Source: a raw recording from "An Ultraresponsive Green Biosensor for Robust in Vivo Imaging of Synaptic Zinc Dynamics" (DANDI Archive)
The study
Many cortical synapses release zinc with glutamate. The authors test whether hpGRISZ, a green zinc sensor expressed by virus in neurons, can report sound-evoked synaptic zinc in living mouse auditory cortex, before and after infusion of ZX1 (an extracellular zinc chelator) or control ACSF.

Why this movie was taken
It is one mouse (SY0507, female, PV-Cre, P55, right auditory cortex) of several in the before/after comparison; this one received ZX1. Wide-field imaging, 470 nm excitation. Top row: mean of 26 trials before infusion; bottom: 25 trials starting 71 min after the top row's ended. Left: fluorescence, with separate contrast for each row. Right: dF/F against the 1 s before sound, black -0.6%, mid-grey none, white +0.6%, smoothed, dim pixels damped, middle half of trials averaged at each pixel. A 100 ms broadband sound (6-64 kHz, 60 or 70 dB, pooled) starts at 1.5 s in both rows. Clip 0 to 8.4 s, 85 frames, about 0.1 s apart (two 20 Hz frames averaged). No scale given. Bleaching, movement, stray light and blood flow are uncorrected; single trials cannot be seen.

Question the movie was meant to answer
Does fluorescence change around the sound, where and when, and does this differ between the rows?

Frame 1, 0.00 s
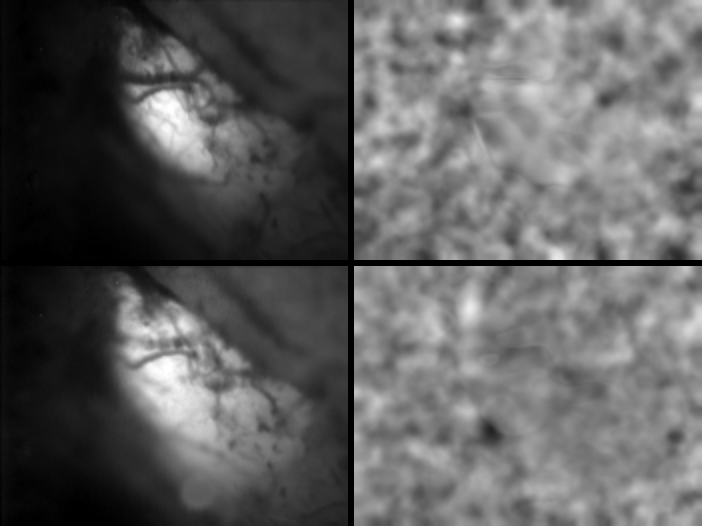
The auditory cortex here is seen through a window, where neurons carrying hpGRISZ, presumably on their outer surface, glow in the bright patch between darker surroundings. Blood vessels cross it as dark lines because haemoglobin absorbs both excitation and emission light. In auditory cortex generally, the transporter ZnT3 loads zinc into the glutamate vesicles of many intracortical neurons, especially in upper layers (PMC10514716). The thalamus holds little ZnT3 protein (PMC13565375), though some thalamic neurons do release zinc in cortical layer 1 (PMC10256168). Sound should therefore drive thalamic input and then recurrent cortical firing, which probably releases most of the zinc into and around synaptic clefts, where it can modulate NMDA, AMPA and other receptors before it is cleared. A sensor facing that space should brighten briefly. ZX1 binds extracellular zinc, so it should blunt a truly zinc-dependent rise, though flavoprotein autofluorescence and blood-volume changes could also contribute to the signal.

The cortex is now 1.5 s before the sound, in ongoing, unstimulated activity. In both rows, dF/F over the expressing tissue stays near mid-grey with no coherent patch, and the strongest mottling lies mostly in dim surroundings, where noise dominates. Thin lines near vessels and the window edge probably reflect slight movement. Resting zinc cannot be compared between rows, since each fluorescence image has its own contrast and dF/F removes the baseline.

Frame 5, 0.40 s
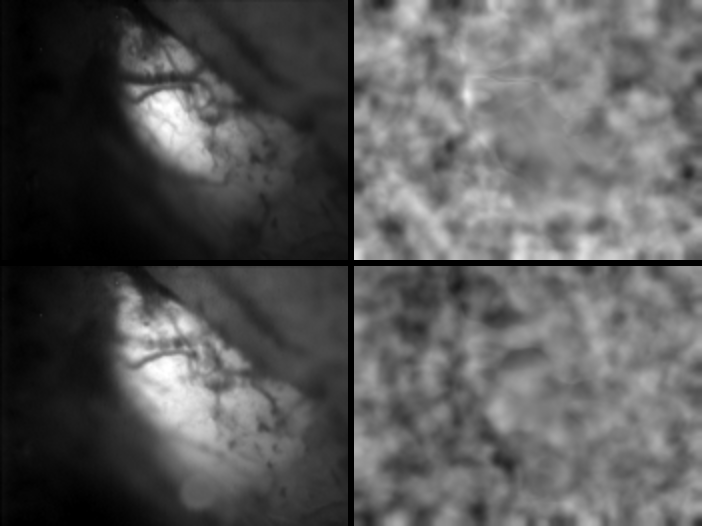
The cortex is still more than a second from the sound, and no sustained zinc signal has developed in either row. Before ZX1, dF/F rises briefly by about 0.3% over the brightest expressing tissue, concentrates along its sharp outer border by 0.2 s, and at 0.3 s is paired with a dark band on the opposite side. By 0.4 s it has almost gone. A bright edge facing a dark one is what a tiny shift of the brain would produce, and the horizontal vessel does shift at 0.2 s, by nearly the same amount and in the same direction in both rows. A shift repeated in two separate sessions points to movement tied to trial start rather than breathing out of step with the trials. Residual spontaneous activity could add to the broader early brightening, but bursts not locked to the trial should largely average out.

After ZX1 the same tissue shows only weak, changing mottling despite the similar shift, because its glow falls off less steeply at the edges. With no stimulus yet, this difference cannot be credited to chelation. It does show that pre-infusion averages can fluctuate by a few tenths of a percent without sound, so an evoked response must be judged by its timing after onset and its spread through the tissue, not just its presence.

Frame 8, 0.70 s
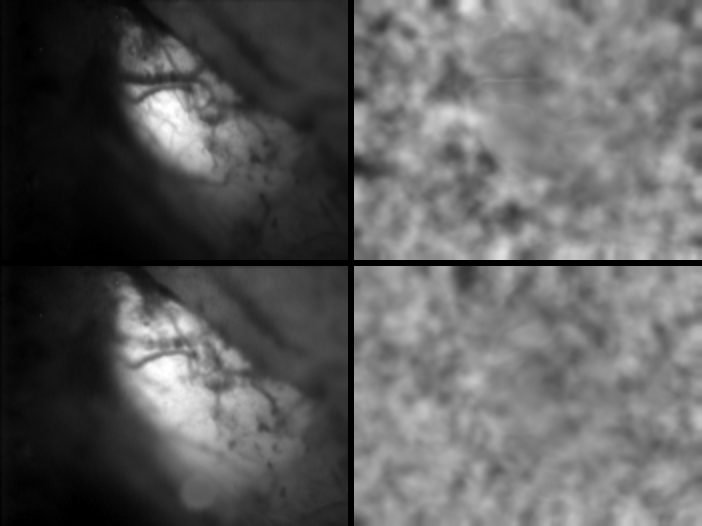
Auditory cortex is still unstimulated, and neither row shows zinc release building up. Before ZX1, the expressing tissue brightens along its steep outer flank at 0.5 s, while a dark spot appears beside the horizontal surface vessel. By 0.6 s only a thin dark rim remains along the same flank, and by 0.7 s the tissue is nearly uniform mid-grey. Paired bright and dark changes at the sharpest edge and at a vessel fit a brief displacement of the brain, with the vessel sliding over bright tissue, better than synaptic zinc.

The vessel's displacement, present since the start of the clip, eases from 0.5 to 0.7 s and does so similarly after ZX1. The brain therefore seems to be settling from a disturbance near trial start, with the one-frame jolt at 0.5 s added before infusion.

After ZX1 the tissue stays quiet throughout. Both rows now sit near baseline, partly because the reference window has begun.

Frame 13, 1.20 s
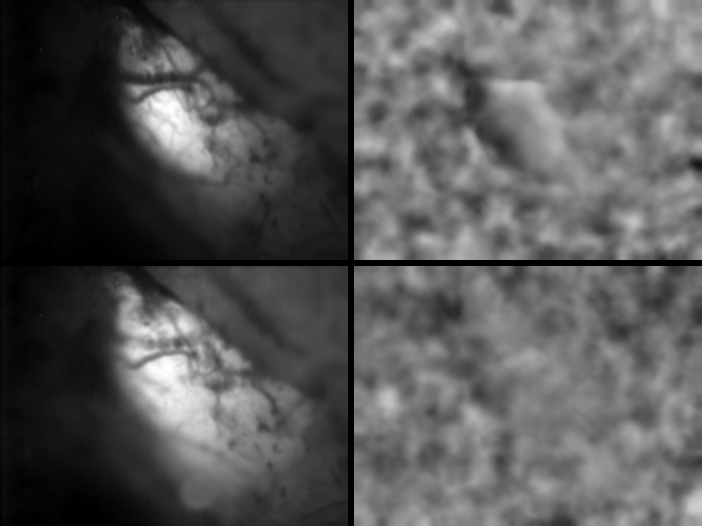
Auditory cortex is still 0.3 s from the sound, and the pre-infusion signal here points to displaced tissue rather than zinc release. The expressing tissue brightens faintly along its outer flank at 0.8 s and is near uniform by 1.0 s. At 1.1 s that flank darkens, and by 1.2 s the dark band is stronger, paired with brightening on the opposite side and along the horizontal vessel's lower border. A small shift of bright tissue away from the dark surround and toward the vessel would produce all three, whereas synaptic zinc should not trace both edges with opposite signs.

The shift is now opposite to the one at 0.2 s. The vessel has crossed through its reference position in both rows, so the brain is probably drifting slowly through each trial, with breathing or pulse adding smaller changes.

After ZX1 the tissue stays near baseline although its vessel moves by almost as much. This difference precedes any sound, so it gives no evidence of chelation, and the pre-infusion reference itself contains movement.

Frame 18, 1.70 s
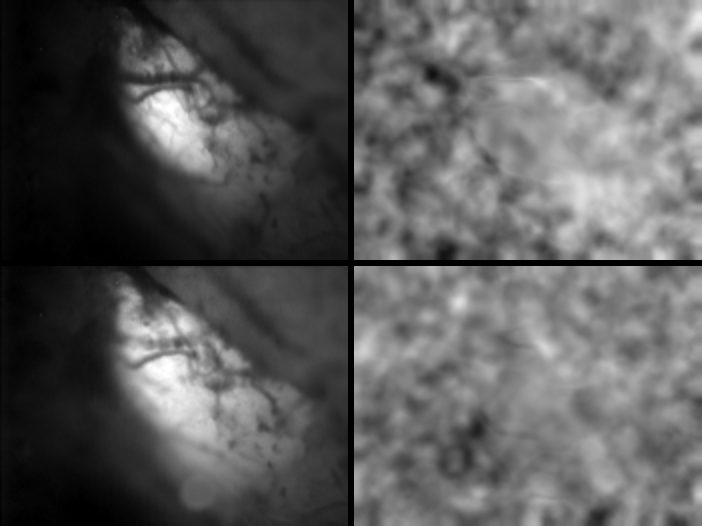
Sound has now driven auditory cortex, and a first hint of a response appears before ZX1. During the 100 ms sound, at 1.5 and 1.6 s, the brightest expressing tissue stays at or slightly below baseline, while bright and dark bands that change places along the horizontal vessel indicate continuing movement. By 1.7 s, just after the sound ends, dF/F lifts by about 0.2% over the dimmer, vessel-rich part of the expressing tissue, some four times its pre-sound fluctuation, and by about 0.4% at its lower margin.

This diffuse, single-signed rise does not look like a shifted edge, and the vessel is back at its reference position at 1.7 s. Its delay would suit recurrent cortical firing releasing zinc, with the sensor's binding time added, and is early for a blood-flow response. Flavoprotein fluorescence fits as well, since it appears 0.2 to 0.3 s after sound onset in mouse auditory cortex (PMC3714279). Because it is one frame, it must persist to count as evoked.

After ZX1 no comparable rise appears in the expressing tissue, but it is too early to credit chelation.

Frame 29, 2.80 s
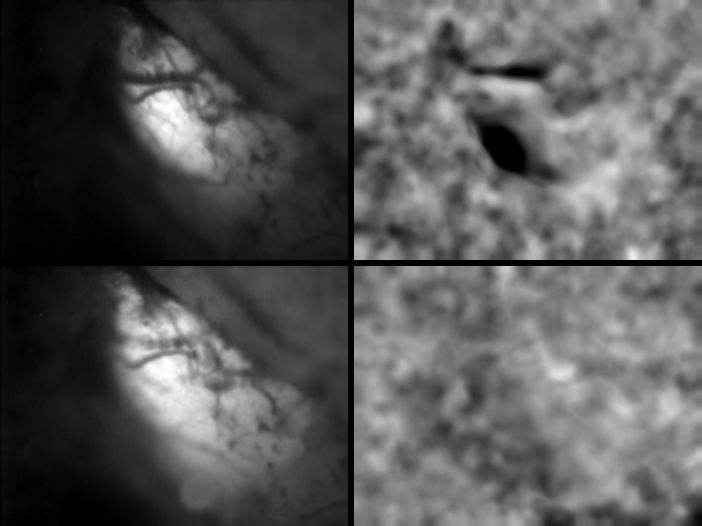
Before ZX1, auditory cortex now shows a response that outlasts the sound. The vessel-rich tissue brightens to about 0.3% by 1.8 s and holds there to 2.5 s, then halves by 2.8 s. Its lower margin sharpens into a focus near 0.5% through 2.7 s, easing to 0.3% at 2.8 s. The brain's small shift would slightly darken that margin, so movement does not explain the rise. Zinc released by recurrently active synapses fits. So does flavoprotein fluorescence, which in mouse auditory cortex peaks about 0.6 s after sound onset (PMC3714279). Dim tissue beyond the bright patch also brightens, so autofluorescence or scattered light may contribute.

A different process then takes over the brightest tissue, which darkens strongly between 2.5 and 2.8 s. About a second after sound, functional hyperaemia could be adding light-absorbing haemoglobin. However, the horizontal vessel darkens along its upper border and brightens below as its shift grows, so movement contributes.

After ZX1, a weaker rise of about 0.1% appears over the vessel-rich tissue from 2.0 s, with no clear focus, while a short streak beside a vessel brightens. The strong darkening is absent. Chelation could shrink the rise, but ZX1 also lowers sound responses of principal neurons (PMC5876454), so weaker activity or changed imaging conditions remain possible.

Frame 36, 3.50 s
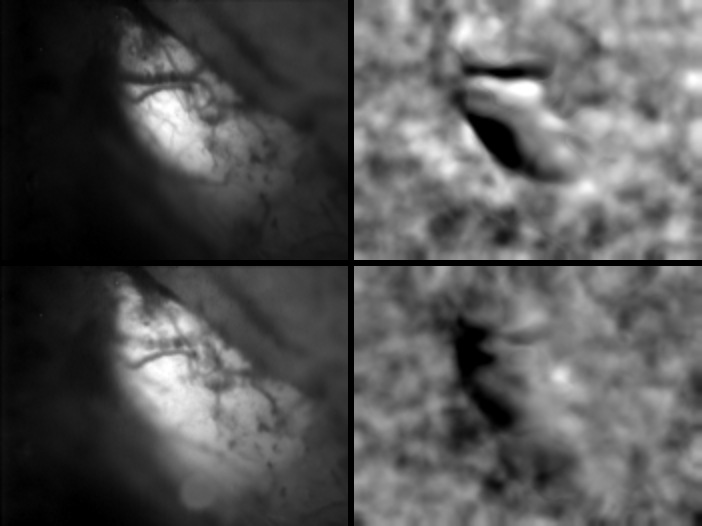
Before ZX1, auditory cortex stays in the late state that followed the sound, in which displacement explains most of the darkening while the earlier rise lingers. Darkening persists in the brightest tissue, easing briefly at 3.0 s, and by 3.5 s stretches along its steep outer flank. The horizontal vessel keeps its dark upper and brighter lower border. A shift of the size seen at the vessel would produce roughly two-thirds of the darkening, so haemoglobin absorption may supply the rest. Sound-evoked body movement or blood-volume swelling could hold the brain there, although drift in this direction had begun before the sound. The lower margin stays 0.3 to 0.4% above baseline and the vessel-rich tissue about 0.2%; this shift would slightly darken the margin, so movement does not sustain that rise.

After ZX1, the outer flank also darkens, first clearly at 3.0 to 3.2 s, easing at 3.3 s, then strongest at 3.5 s. Such rapid reversal suggests movement rather than slow chelation or blood flow, but the vessel shifts much less than before infusion, so local blood volume could add. A late darkening therefore occurs in both rows, differing in timing and shape, while a small bright spot among the vessels, possibly a vessel shift, persists.

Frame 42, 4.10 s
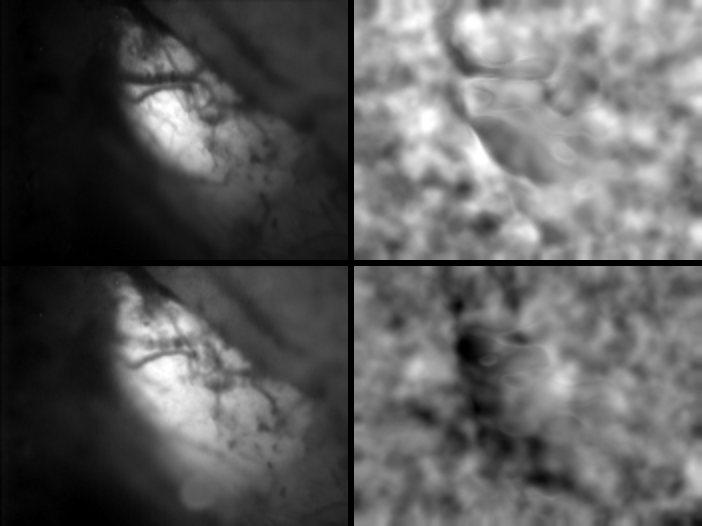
Before ZX1, auditory cortex returns most of the way to its pre-sound position, and the speed of the last step argues against slow clearance of zinc or blood. The brightest tissue stays strongly dark through 3.8 s, weakens at 3.9 and 4.0 s and recovers almost completely by 4.1 s. The horizontal vessel slides back over the same steps, losing about three-quarters of its displacement, so the brain settled back mechanically. A smaller haemoglobin contribution remains possible.

A bright rim just outside the flank accompanies the darkening and outlasts it, which an inward shift alone would not predict; scattered light or a slight focus change could add. The lower margin eases only from about 0.45 to 0.3% as the darkening clears, and the vessel-rich tissue stays near 0.2%, so that rise is separable from displacement. It is still not secure evidence of zinc, because even the dark surround brightens by about 0.1% at 4.1 s.

After ZX1, the outer flank keeps darkening and easing, weaker at 3.7 s, stronger at 3.8 to 3.9 s and weaker again by 4.1 s. This again suggests movement, with only a faint inner lift.

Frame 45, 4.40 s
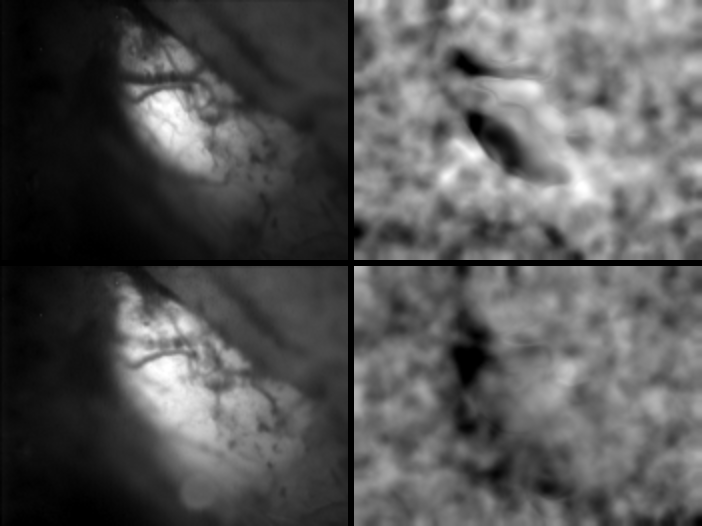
Before ZX1, auditory cortex slips back into the displaced state within a few tenths of a second of settling. The brightest tissue darkens again by 4.2 s and is darkest at 4.4 s, as the horizontal vessel resumes its shift and its upper border darkens at 4.4 s above a bright lower border. A collapse and return within about 0.3 s is too quick for blood volume alone and suggests recurring displacement, perhaps from breathing or body movement, possibly over a slower haemoglobin component. The lower margin, still raised by about 0.35% at 4.2 s, brightens to nearly 0.5% at 4.4 s, almost 3 s after the sound. The accompanying shift would slightly darken that site, so movement is a poor explanation; prolonged activity, autofluorescence or a local vessel change could be responsible, and zinc is not shown.

After ZX1, darkening gathers where the vessels meet the outer flank, peaks at 4.3 s and shrinks by 4.4 s without vanishing. Movement at this steep edge remains likeliest, though local vessel dilation could add. The inner tissue shows only a faint lift.

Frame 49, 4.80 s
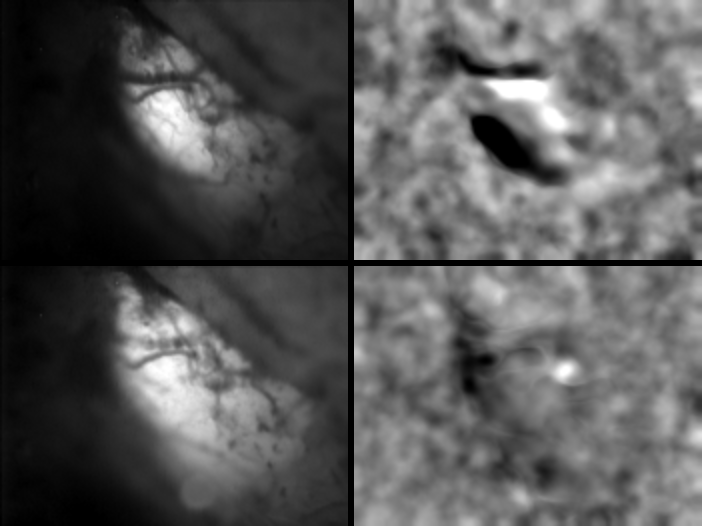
Before ZX1, displacement again dominates the signal from auditory cortex, now more than 3 s after the sound. The dF/F darkening eases slightly at 4.5 s and strengthens abruptly at 4.6 s, but the vessel keeps sliding from 4.4 to 4.8 s until its shift has about doubled, and the brightest tissue falls about 1% below baseline. Brightening also grows along the tissue's inner, vessel-rich side. Dark flank, bright opposite side and two-signed vessel together fit tissue shifting inward from its flank and across the vessel; hyperaemia alone would hardly do this within a few tenths of a second.

The lower-margin signal eases from nearly 0.5 to 0.3% while displacement grows, and the vessel-rich tissue falls to about 0.1%. The long tail of the earlier rise is therefore fading, or is being partly offset by the shift, which slightly darkens the margin.

After ZX1, flank darkening weakens at 4.5 s and returns patchily. The small spot among the vessels brightens by 4.7 to 4.8 s, probably from local vessel movement or narrowing; this late, focal rise is not good evidence of zinc release.

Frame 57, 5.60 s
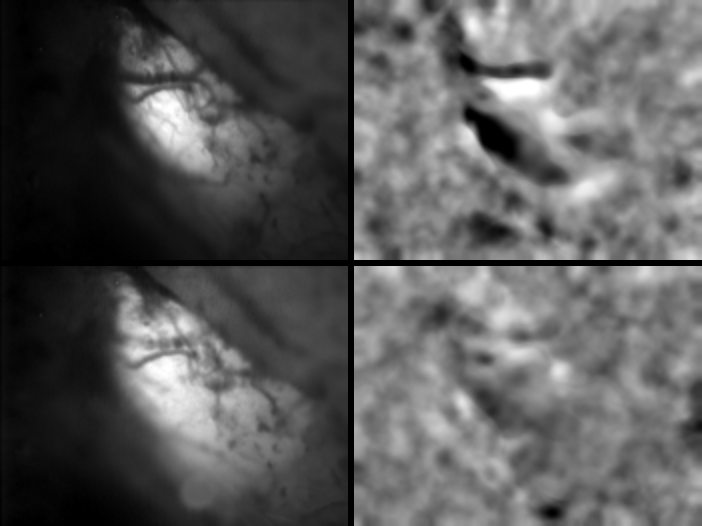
Before ZX1, auditory cortex remains in its late, movement-dominated state about 4 s after the sound, with no new tissue-wide rise that can be assigned to zinc. The vessel's dark upper border fades by 5.1 to 5.2 s, but its bright lower border and the dark flank stay, and its displacement eases only by about a third. The shift therefore relaxes partly rather than reversing. The flank then weakens markedly by 5.5 s and darkens again at 5.6 s as the vessel border strengthens. At 5.5 s the vessel has hardly moved, so a brief change of light or focus, or a few unlike trials, probably pales the flank over a continuing shift; blood volume alone would not reverse so fast.

The vessel-rich tissue now stays within about 0.1% of baseline, while the lower margin falls to about 0.2% and brightens once more to 0.4% at 5.6 s. This single frame is too brief to count as a renewed response.

After ZX1, flank darkening spreads at 5.2 s and eases by 5.5 s. The spot among the vessels peaks at 5.1 s, nearly vanishes by 5.5 s and partly returns at 5.6 s, fitting local vessel movement or calibre change.

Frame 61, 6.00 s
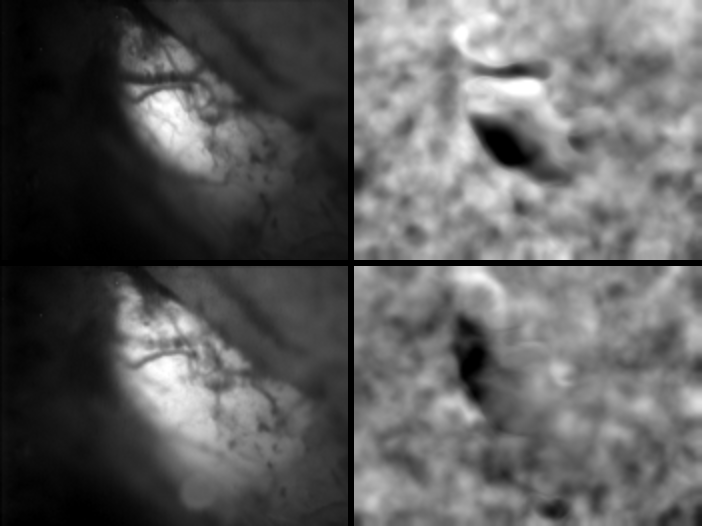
Before ZX1, auditory cortex reaches its greatest displacement more than 4 s after the sound, with no new rise that fits zinc release. Darkening spreads along the bright tissue's outer flank by 5.7 s, peaks at 5.8 s, when the brightest tissue is about 1.4% below baseline, and shrinks by 6.0 s, while the horizontal vessel stays dark above and bright below. The vessel's shift peaks at the same moment and eases by about a third at 6.0 s. Flank and vessel thus move together, and the shift is enough for roughly two-thirds of the darkening; slower haemoglobin absorption may supply the remainder. The lower margin stays weakly raised, at 0.2 to 0.3%, without following the flank, while the vessel-rich tissue is back near baseline.

After ZX1, the flank is near baseline at 5.8 to 5.9 s, then darkens abruptly beside the vessels at 6.0 s, while a bright arc persists at the tissue's upper tip. Such a jump is too fast for chelation or blood volume. A similar arc appears before infusion, suggesting movement of the same steep edge in both rows.

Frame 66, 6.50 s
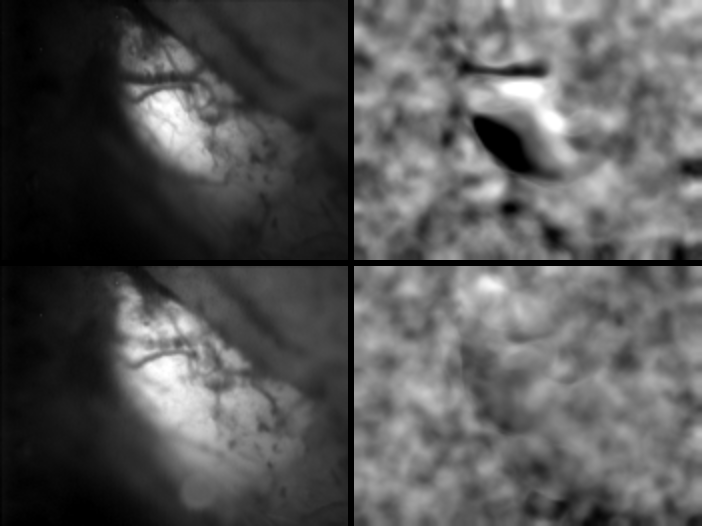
Before ZX1, auditory cortex stays displaced about 5 s after the sound, with nothing resembling renewed zinc release. The outer flank darkens more widely to 6.2 s, shrinks by 6.3 s, almost clears at 6.4 s and is strongly dark again at 6.5 s. At 6.4 s the horizontal vessel's upper border also pales, yet its lower border and the inner, vessel-rich edge stay bright, and its displacement eases by only about a fifth. The tissue has therefore not returned. A brief, broad brightening, perhaps from fluctuating light or focus or from a few unlike trials, was probably added to a continuing shift; the average of all trials still leaves the brightest tissue about 0.7% below baseline. Such fluctuations could also ride on a slower haemoglobin darkening.

After ZX1, the flank darkening of 6.0 s weakens by 6.1 s, returns patchily at 6.3 to 6.4 s and is nearly gone at 6.5 s. This flicker, without a sustained rise, resembles small movements or light fluctuations more than zinc or its chelation.

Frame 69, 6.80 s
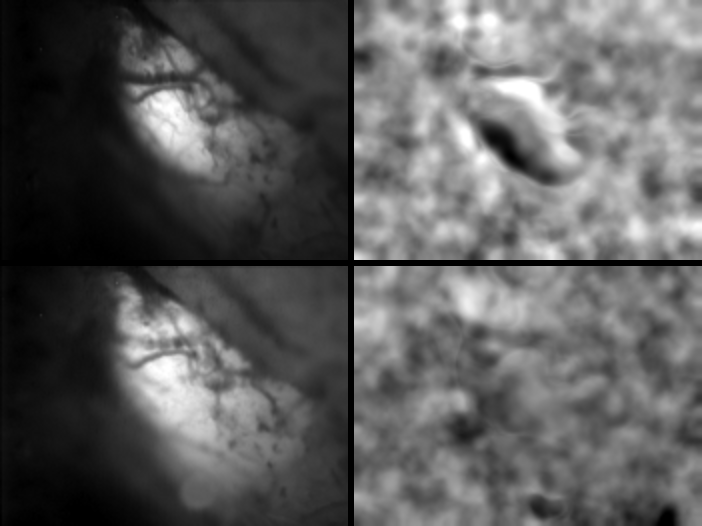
Before ZX1, auditory cortex remains displaced more than 5 s after the sound, but the displacement changes direction. Bright tissue still looks shifted inward from its outer flank: the flank is dark, while the inner, vessel-rich edge and the lower border of the horizontal vessel stay bright throughout. Haemoglobin alone would not brighten that inner edge, and zinc release this late would hardly follow it so closely.

From 6.7 to 6.8 s the flank's dark band narrows and pales and the vessel's upper border fades. The shift across the vessel falls by almost half in this step, whereas the inward shift is at its largest, which keeps the inner edge bright. A bright rim returns outside the flank, which the shift alone does not explain, so a slight light or focus change may add.

After ZX1, the tissue's upper tip stays mildly bright, with a dark neighbour at 6.7 s, and small dark patches return on the outer flank. Edge movement remains likelier than zinc, and no tissue-wide rise appears.

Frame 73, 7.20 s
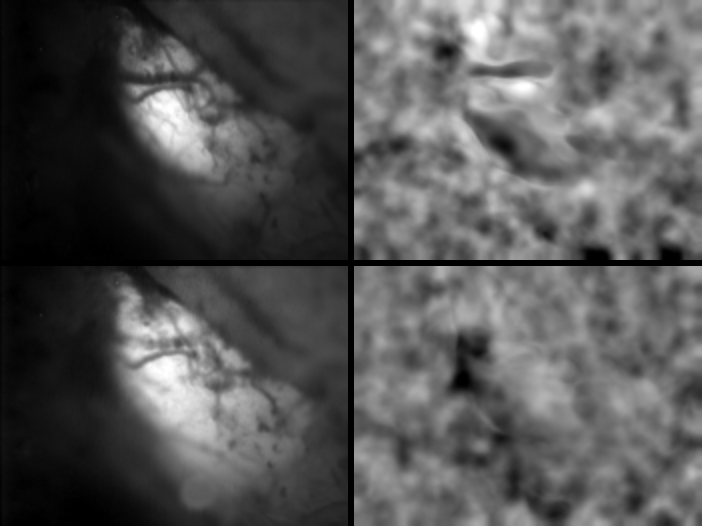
Before ZX1, auditory cortex stays in the late, movement-dominated state more than 5 s after the sound, and the inward part of its displacement now relaxes. At 6.9 to 7.0 s the darkening gathers into a deep, compact patch in the brightest tissue while the inner edge loses much of its brightness. By 7.1 s the inward shift has fallen to a fraction of its 6.8 s value, which accounts for the fading inner edge. The shift across the horizontal vessel persists, so the vessel stays dark above and bright below. The bright rim outside the flank varies from frame to frame and may reflect light or focus.

By 7.1 s the patch thins along the flank, and by 7.2 s it is much weaker in dF/F. The average of all trials nevertheless stays about 0.7% below baseline there, so the tissue has not recovered; a few unlike trials or brief light changes may shape these reversals. Slow haemoglobin absorption could underlie what remains. No renewed zinc rise appears.

After ZX1, the outer flank where the vessels meet it darkens patchily from 7.0 s and strongly at 7.2 s, with only a faint inner lift. This again suits movement at a steep edge; local vessel dilation could add.

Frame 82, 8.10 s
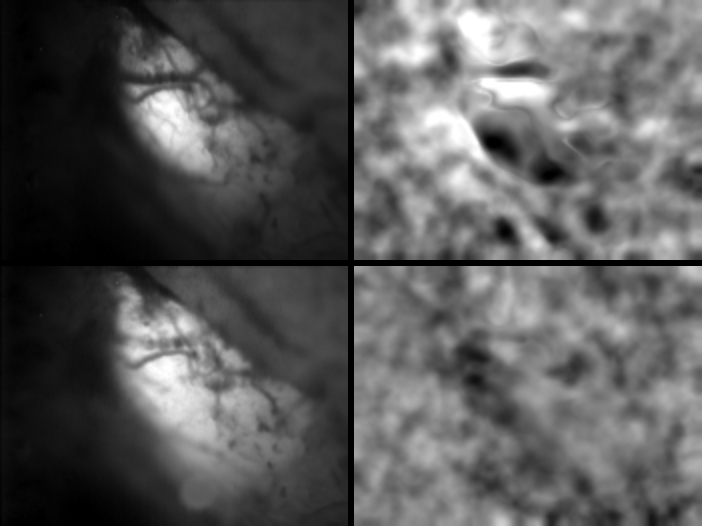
Before ZX1, auditory cortex now drifts back toward its pre-sound position more than 6 s after the sound, with no rise that fits zinc release. The horizontal vessel loses about two-thirds of its displacement between 7.3 and 8.1 s, and darkening of the brightest tissue lessens overall. On top of this trend the tissue flickers: it is strongly dark at 7.3 s, darkens into a compact patch at 7.4 s, loses most of it by 7.5 s, pales by 7.7 s and darkens along its flank again at 7.9 s. The lower margin, raised ever since the sound, reaches baseline by 7.9 s.

At 8.1 s the tissue holds two deep dark spots beside a broad bright rim outside the flank, and a bright band lies below the vessel. The image is slightly blurred in this frame, so defocus could dim the tissue and brighten its rim, while the vessel's opposite-signed borders still require a shift. Slow haemoglobin absorption could underlie the dark state but not its reversals.

After ZX1, flank darkening extends at 7.4 s, nearly clears by 7.8 s and returns mildly by 8.1 s. The rows therefore differ in apparent movement as well as treatment, so their late contrast cannot show chelation.

